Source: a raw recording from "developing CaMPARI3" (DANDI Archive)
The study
CaMPARI is a calcium sensor that violet light converts permanently from green to red while calcium is high. Its fluorescence also dims reversibly on binding calcium, opposite in sign to GCaMP. To develop CaMPARI3, the authors expressed CaMPARI1 and candidate variants in mice with viral vectors and compared them by two-photon imaging of living visual cortex.

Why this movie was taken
It is one of many recordings in that comparison. Mouse phpV10-6 expresses CaMPARI1 variant 10 after retro-orbital injection of a PHP.N-capsid virus. Visual cortex was imaged at 950 nm, 120 µm deep by the recording's name, during visual stimulation of unrecorded type and timing. Left: fluorescence; active neurons should darken. Right: the same area, with dimming below each pixel's 85th percentile in this clip, in noise units, shown as white. The clip covers 0 to 59.6 s in 150 frames, each averaging 12 raw frames (about 0.4 s), from the first 1800 of 9640. It is a 172 x 172 px crop of a 512 x 512 field, placed to include the clearest local dip in the authors' traces, so not a random sample. Both panels are smoothed; motion and bleaching are uncorrected. Mottle is noise; movement, bleaching, stray light or vessel shadows can also show. Scale not recorded.

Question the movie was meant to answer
Does this variant's fluorescence change during visual stimulation, and if so, where, when and for how long?

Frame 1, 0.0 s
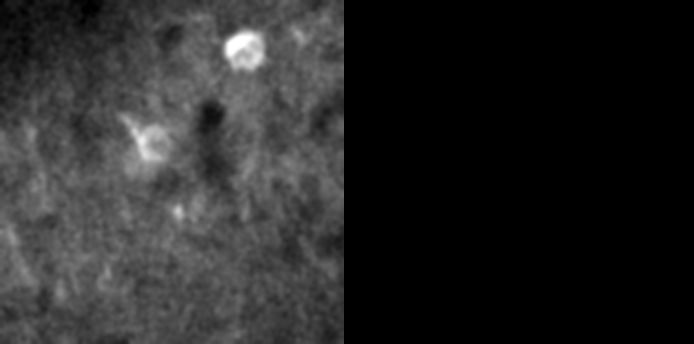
Neurons in the upper layers of visual cortex, probably near the layer 1/2 border at this depth, are making CaMPARI1 variant 10 from a viral gene. When visual input drives a neuron to spike, voltage-gated channels let calcium into the soma and dendrites. Calcium binds the sensor's calmodulin domain and dims its green form; pumps and exchangers then clear the calcium and fluorescence recovers. Permanent conversion would also need violet light, so this recording probes only the reversible dimming: whether, where and for how long visual stimulation produces it.

Two cell bodies stand out from dim, mottled neuropil, a mesh of fine axons and dendrites. One has a bright rim around a dimmer centre, as expected if sensor fills the cytoplasm and is sparse in the nucleus. A tapering process meets its edge; it could be this cell's dendrite or a neurite of another cell passing beside it, which a single plane cannot show. The other soma is rounder and much brighter, which may mean stronger expression rather than lower calcium. The dark gaps between them are probably vessels or unlabelled cells.

No dimming is marked anywhere, so neither soma shows a detectable calcium rise. That fits a resting state, but bleaching would also make the opening frame among the brightest, so the blank map does not prove silence.

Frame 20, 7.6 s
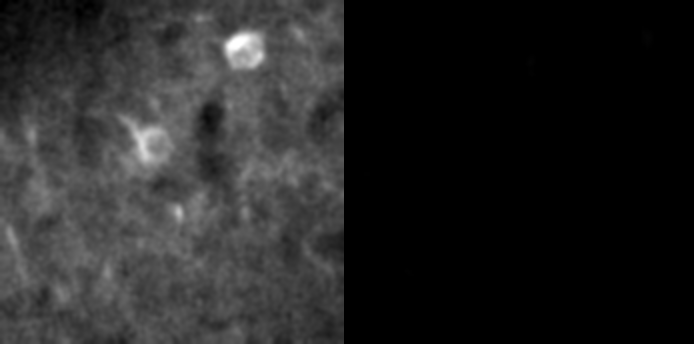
Both neurons lose some brightness in these 7.6 s, although the dimming map stays blank because they remain above its reference level. Measured above the local neuropil, the brighter soma falls about 12% over the first 5 s and then holds, while the whole field falls about 3%. Fast early bleaching under the laser would begin like this. The neuron with the process falls about 15%, mostly between 2.8 and 4 s, and regains roughly half of that by 7.2 s. Bleaching cannot rebound, so a small, short calcium rise is possible in this cell, but the change is only a few times the noise.

No strong response appears. Either visual drive has not made these cells fire strongly, or they are firing too sparsely for this sensor: a single spike admits little calcium, most of it quickly bound by the cell's own buffers, so only a small fraction of the sensor would dim. Without stimulus times, these cannot be separated.

The tissue does not move detectably. The somata and fine processes keep their positions and sharpness, so the small changes in the rim of the neuron with the process are no more than noise and that cell's own brightness.

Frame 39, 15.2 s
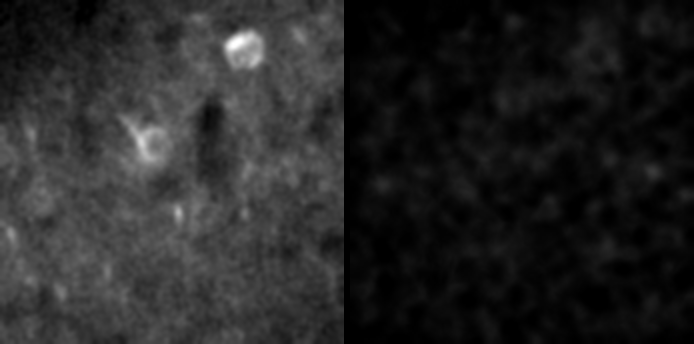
The tissue dims gradually and almost everywhere, by about 6% between 9.6 and 15.2 s, which does not look like individual neurons responding. The fall has no sharp onset. Visually driven spiking would usually darken particular somata and their dendrites quickly, with slower recovery as calcium is cleared. Bleaching, a change in light, or a shared calcium rise in many axons and dendrites could all produce this. A focal shift is unlikely, because fine processes stay as sharp and as well placed as before.

Both somata lose somewhat more than the field, about 12 to 14% above their local neuropil. The brighter neuron shows the clearest hint of its own signal: it dips at about 13.2 s, regains around 5% by 14.8 s, then falls again, and bleaching alone would not turn back. Calcium in its cytoplasm could do this, but the change is small. The neuron with the process falls smoothly, so neither cell yet shows a convincing response.

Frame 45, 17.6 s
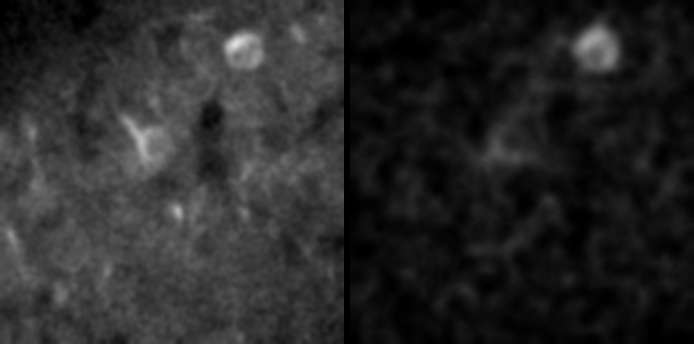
Both neurons now begin to dim well beyond their surroundings, most probably because calcium is rising in their cytoplasm. The brighter soma drops fastest after 16.4 s and by 17.6 s has lost about a third of the fluorescence it had above the neuropil at 8 to 10 s. The neuron with the process has lost over a quarter. The field as a whole loses only about 1% over the same 2.4 s. The marked dimming is weaker in the brighter cell's centre, as expected if most sensor lies in the cytoplasm around the nucleus. Repeated spiking would build calcium over seconds like this if entry outpaced clearance.

Movement is a poor explanation here. The somata, the dark gap and the small bright processes keep their positions, and fine structure in the neuropil is as sharp as before, so neither a sideways nor a focal shift large enough to dim the somata is evident. The process beside the second soma stays bright while that soma's rim fades. Either calcium has not risen in it, or it is a neurite of another cell that only passes by.

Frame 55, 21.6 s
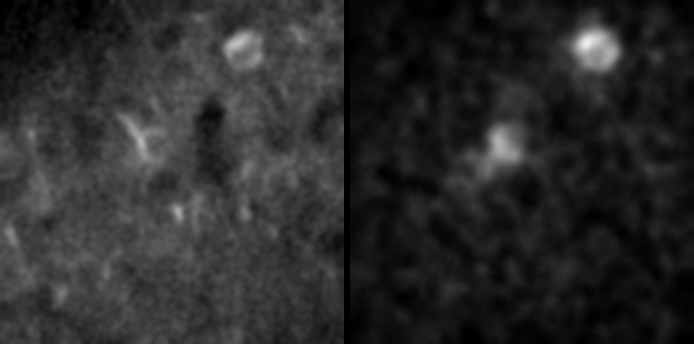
Both neurons dim, ease and dim again together, so they probably share a calcium-raising input. The brighter soma is 44% below its earlier level at 18.8 s, recovers to about 30% below by 20.4 s, and is back to 45% below at 21.6 s. The neuron with the process follows the same course, about 36%, 29% and 53% below. The map shows it more weakly only because this cell has less sensor; in proportion it loses at least as much by the end. A second burst of shared drive would do this, reloading calcium before the first load had been cleared and the sensor had released it.

The partial recovery shows that bleaching alone cannot explain the dimming. Tissue movement does not fit either: the neuropil and other fine processes between and around the two cells do not change with the somata, and nothing shifts sideways. The second soma's rim fades around its whole circumference, and dimming marked over its centre says little, since the map is blurred enough to spread the rim inward. The process beside it stays bright, as a separate neurite would.

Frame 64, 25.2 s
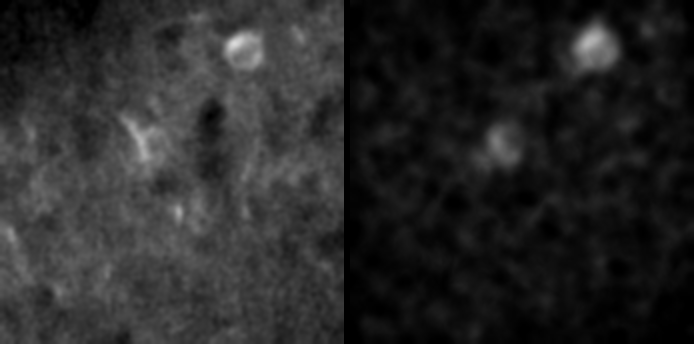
Both neurons reach their deepest dimming and then begin to recover together, as expected if shared drive kept both firing and then slackened. At 23.2 to 24.0 s each soma has lost roughly 60% of the fluorescence it had above the neuropil at 8 to 10 s, so in proportion the two respond about equally. By 25.2 s each is still about 40% down, as clearance begins to outpace entry.

The change is confined to the cells. Each soma darkens as a clean disc, rim and centre of the brighter one in the same proportion, while the surrounding neuropil and scattered bright processes change no more than between any two quiet moments. Somata are roughly 10 µm wide and change little when displaced by a few microns (PMC7318612), so a shift that removed 60% of both would have transformed the finer structures first.

The process beside the second soma keeps its brightness and now runs as a straight line past the faded cell. It therefore probably belongs to another neuron that is not active, although a dendrite spared by the calcium rise cannot be excluded. A fainter extension at the other end of the same edge does dim with the soma, and is the better candidate for this cell's own dendrite.

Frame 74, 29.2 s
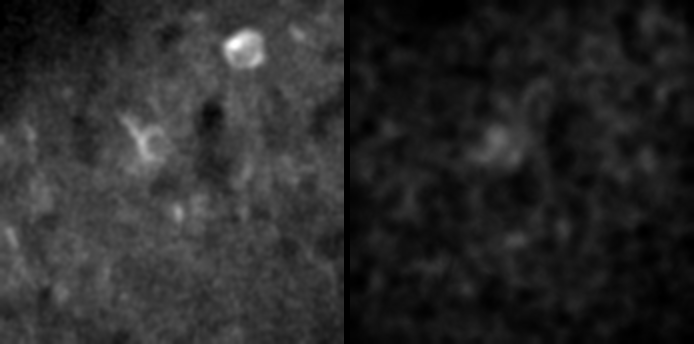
Both neurons recover most of their fluorescence and then, from about 28.4 s, start to dim again together. At 28.0 s the brighter soma is within about 6% of its level before the episode, while the neuron with the process is still nearly a quarter below, so its recovery is incomplete even though little is marked. This fits firing that fell away, with pumps and exchangers removing calcium and the sensor releasing what it had bound. Half of this recovery takes about 1 to 2 s after 24 s. Purified CaMPARI1 releases calcium with a half-time near 2.4 s (0.29 per second, PMC6202339), so the sensor may recover more slowly than the calcium itself, and this variant's own rate is not known here. Such a large return rules out bleaching as the main cause.

The second soma's rim re-forms around its nucleus because the sensor there brightens again; the neuropil and fine processes around it do not change focus. By 29.2 s the brighter soma has lost about 8% from its 28 s level and its neighbour about 18%, so the new dimming is shared, though the map marks it chiefly in the neighbour.

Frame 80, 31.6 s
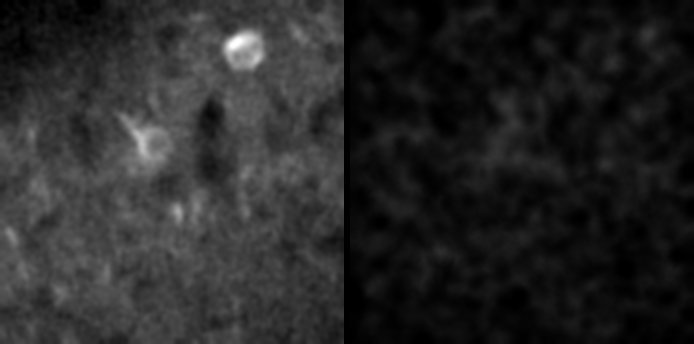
Both neurons complete a smaller second dimming, lowest at 30.0 to 30.4 s. Compared with 28 s, the brighter soma loses about 15% and the neuron with the process about 22%, while the field changes by about 2%, so this is again a shared event and not confined to one cell. A short burst of spikes probably reloaded both somata before the first calcium load had been fully cleared and released by the sensor.

By 31.6 s both have climbed back only to about where they stood at 28 s. The brighter cell is still about 9% below its level before the long episode and its neighbour about 22% below, so recovery is under way rather than complete. The marked dimming over the middle of the second soma does not argue against calcium, because the map's blur spreads the signal of the cytoplasm across the nucleus. The rim looks more closed as the cell brightens, and no displacement of the surrounding tissue accompanies it.

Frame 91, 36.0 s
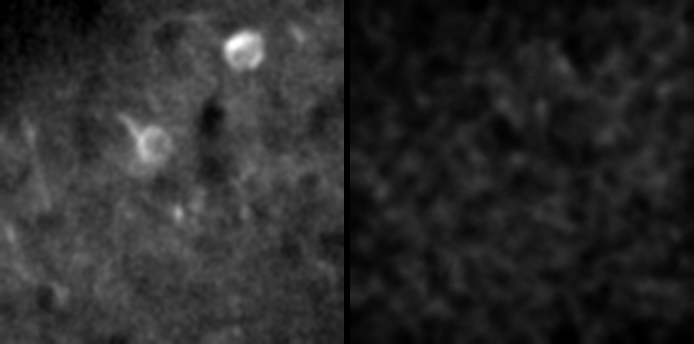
Both neurons finish recovering. Between 31.6 and 35.2 s the brighter soma gains a further 11% and the neuron with the process about 25%, bringing both, measured above the local neuropil, back to their levels before the long episode. From first dimming to full return the two cells therefore took about 20 s, with two deep dips and a smaller third one. Calcium is probably back near baseline, with pumps and exchangers balancing any slow entry. With stimulus timing unknown, this could be a pause between stimuli or a stimulus that does not drive these cells.

Bleaching has not been negligible. The field is about 10% dimmer than at the start, most of it lost before 18 s, so it is the somata's contrast against the neuropil that has returned, not their total brightness. The second soma now shows a nearly complete rim around its nucleus because its sensor has recovered. At 36.0 s the brighter cell dips by about 5% and the neuropil dims slightly, too little to read.

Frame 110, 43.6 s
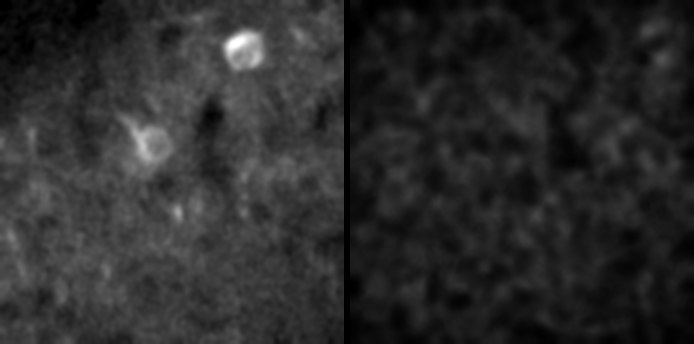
The brighter neuron makes a small, brief dimming of its own early in this interval and otherwise rests. It is about 14% below its 35.2 s level at 36.8 to 37.2 s and has recovered by about 39.2 s. The neuron with the process falls by about 10% at the same time, and the neuropil by about 2%. A short, weak run of spikes in both cells, with some shared activity in the mesh, would fit; a brief change in light could contribute, but would not by itself dim the somata so much more than the field.

Between 39 and 42 s the brighter soma is steady at its full level, so calcium entry and clearance are probably balanced near baseline. Its neighbour dips by roughly 10% from 40.4 to 42 s without it, which is small but suggests that the two cells are not always locked together. From 42 s the brighter soma drifts down by about 5%. The weak streak beside the neighbour at 41.2 s lies outside its soma and is not convincing activity. The tissue itself stays in place and in focus.

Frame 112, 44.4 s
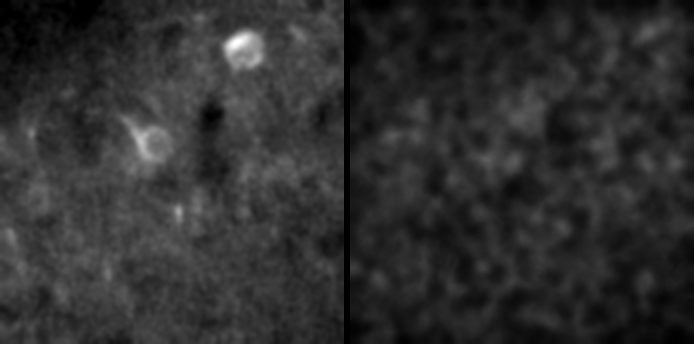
Both somata dim a little over these 0.8 s, each by about 7 to 8% above its local neuropil, while the neuropil itself dims by little more than 1%. This may be the start of a weak shared calcium rise, since both cells go the same way and the brighter one was already drifting down from about 42 s. The map does not single them out from the mottle around them, and a small drop in light would add to it, so over so short a time it remains only a hint.

The weak patches in the neuropil between the neuron with the process and the dark gap are no stronger than others far from either cell. Low-level calcium entry into many axons and dendrites at once could dim the mesh this way. Fine processes and the outline of the gap stay the same within noise, so no focal shift is needed.

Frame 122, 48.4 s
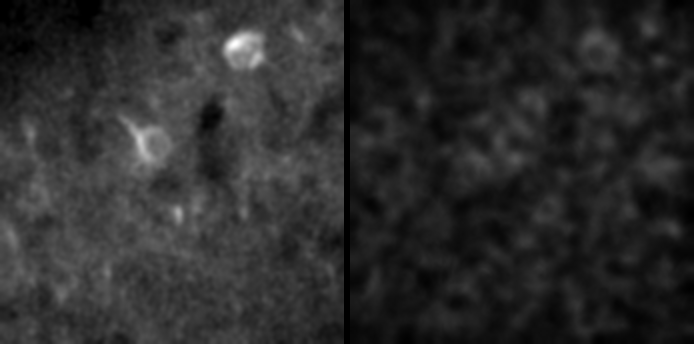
Both neurons go through a modest dimming together. The brighter soma holds about 13% below its quiet level until 46 s, then falls to about 26% below at 47.6 s and turns back by 48.4 s. The neuron with the process falls to about a quarter below its own quiet level by 45.6 s, eases slightly, dips again at 47.2 s and stays near there. In proportion the two lose about the same, although the map marks only a ring over the brighter cell because that cell has more sensor. The ring is weaker over the sensor-poor nucleus, as expected if a short run of spikes raised cytoplasmic calcium and pumps and exchangers soon began to clear it. The loss is less than half that of the long episode.

The neuropil stays about 2% below its level at 39 s, so shared activity in the mesh or slightly weaker light may add a little, but neither would dim the somata this much. The thin streaks of dimming between the neighbour and the dark gap are faint, and the tissue as a whole neither shifts nor loses sharpness.

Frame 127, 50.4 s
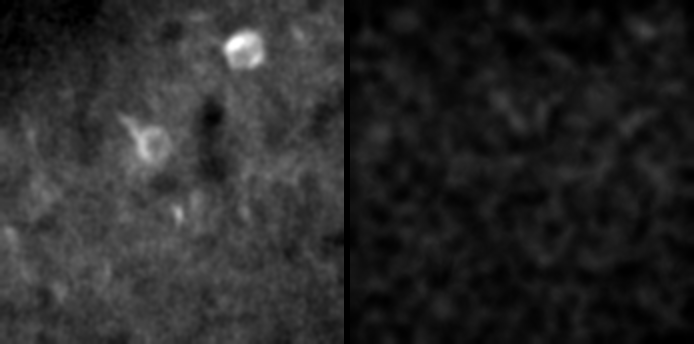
Both neurons recover from the modest dimming. The brighter soma regains its quiet level by about 50.4 s, within 3 s of its low point, and the neuron with the process regains more than half of its loss. For the brighter cell the event lasted about 7 to 8 s in all, from its first drift downward near 43 s, with a deeper dip in the last part. Pumps and exchangers have probably cleared the calcium and the sensor has released what it bound. Recovery again argues against bleaching.

The surrounding neuropil brightens by about 1.5% over the same time, so part of the change is common to the tissue, but the somata rise by some 20%. The second soma's rim looks fuller because its sensor is brighter; the process beside it and the dark gap do not move. The faint streaks of dimming left at 50.0 to 50.4 s, between that soma and the gap, are within the mottle.

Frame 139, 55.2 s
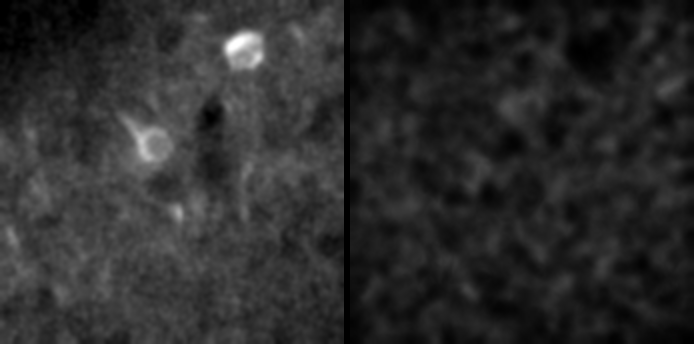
Both neurons rest through these 4.8 s, with no detectable calcium rise in either soma. Above the local neuropil, the brighter cell stays at its quiet level and the neuron with the process climbs by about 13% to the level it had before the long episode, finishing its recovery. Calcium is therefore probably near baseline in both. The even, nearly closed rim around the second cell's nucleus and the clearer dim centre of the brighter one are what recovered cytoplasmic sensor would show.

Bleaching still counts. The field is 10 to 12% dimmer than at the start, and the brighter soma's total brightness is about 11% lower, so the opening frames remain the brightest of the clip so far. Its map is dark here because it dims less than the noise around it, not because it has regained its first brightness. The weak dimming at 55.2 s lies beside the neighbour's lower edge and near the gap, not over either soma, and is too faint to count as firing.

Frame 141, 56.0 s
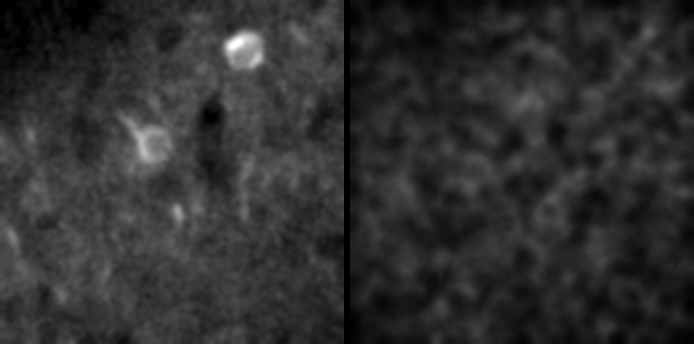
Both somata dim slightly over these 0.8 s, the brighter one by about 9% above its local neuropil and the neuron with the process by about 6%, while the neuropil falls by about 1%. A small shared calcium rise could begin this way, as the two cells have usually dimmed together. The map does not yet separate either soma from the mottle, and slightly weaker light would add to the fall, so this is suggestive only.

The second soma's rim softens a little as it dims, while the process beside it remains distinct. In the long episode that process also stayed bright while the soma faded, which fits a neurite of another cell better than a change of focus. Diffuse neuropil dimming of this kind has come with small dips in the somata before, at about 37 and 44 s, so it may report weak activity shared across the tissue, but its cause is not shown.

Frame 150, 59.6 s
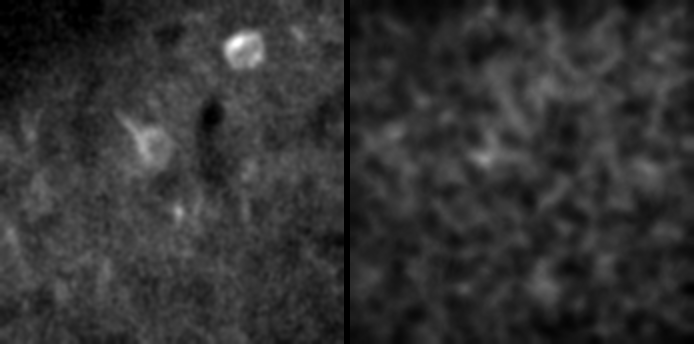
Both neurons end the clip dimming again, which may be the start of another episode. The brighter soma dips by 57 s, partly recovers at 58.0 to 58.4 s, and by 59.6 s is about 18% below its level at 54.8 s. The neuron with the process falls from about 58 s to about 24% below. The map marks chiefly the lower edge of that second soma, but the loss in the two cells is similar. Renewed, shared firing would begin this way; the clip ends before recovery could test it, and the field also dims by about 1%.

Across the minute, this variant's fluorescence fell and recovered in both cells, with its deepest loss, roughly 60%, at 23 to 24 s. That episode ran from 15.6 s, had a smaller dip at 30 s, and had fully recovered by about 35 s. Weaker shared dimming came at about 37 s and from about 43 to 50 s. The dimming was confined to the somata while the neuropil's fine structure stayed in place and in focus, so calcium is the best explanation for the long episode. None can be called a visual response without stimulus times.

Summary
Cortical neurons that spike admit calcium through voltage-gated channels. Calcium binds the sensor's calmodulin domain and dims its fluorescence, which recovers as pumps and exchangers clear the calcium and the sensor releases it. Two labelled somata stood out from dim neuropil. Over the first 18 s the whole field lost nearly 10% of its brightness, probably by bleaching at least in part. From 15.6 s both somata dimmed together, eased near 20.4 s, and at 23 to 24 s had each lost roughly 60% of their fluorescence above the neuropil. They had largely recovered by 28 s, dipped again by about 15 to 22% at 30 s, and returned fully by about 35 s. Weaker shared dimming followed at about 37 s (10 to 14%) and from about 43 to 50 s (about 25%), and both were dimming again when the clip ended. Bleaching cannot recover. Movement cannot easily explain the long episode either, because the surrounding structure stayed in place and in focus. A calcium rise in both cells is the best explanation for it.

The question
The movie answers this partly. The variant's fluorescence changed strongly and reversibly in two somata for about 12 s (15.6 to 28 s), with a further small dip before full recovery near 35 s and weaker episodes later. The 23.6 s frame shows both somata at their dimmest and 35.2 s shows them recovered. A change of focus large enough to remove even a fifth of a soma's fluorescence would have clearly blurred the fine processes, and none did. That makes calcium the likely cause of the long episode; the smaller ones, which came with 1 to 2% dips of the whole field, are less certain. Without stimulus times, no episode can be called a visual response. In other work, CaMPARI1 dimmed in some visual cortex neurons of lightly anaesthetised mice while gratings were shown (PMC9871923), so such a response is plausible.

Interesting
1. The two neurons dimmed together and by nearly the same fraction, in the long episode and mostly afterwards. They may share visual input or a brain-state change such as arousal. In another recording of the same mouse, at 100 µm, two cells also dimmed at about 18 to 22 s from the start, which hints at a common stimulus schedule but could be coincidence, since clips were chosen for clear dips. The stimulus log, with pupil and running records, would separate these.

2. A bright process beside the second soma did not dim while that soma faded, and it ran straight past the cell. I think it belongs to another, inactive neuron; a fainter extension that dimmed with the soma is more likely this cell's own dendrite. A stack through the cell would show which process joins it.

3. Recovery from the deepest dimming was half complete in about 1 to 2 s. Purified CaMPARI1 releases calcium with a half-time near 2.4 s (PMC6202339), so the sensor, rather than the pumps, may set the pace, and bursts a second or two apart may merge. Imaging this variant with evoked spikes of known timing, or beside a faster red calcium sensor, would test this.

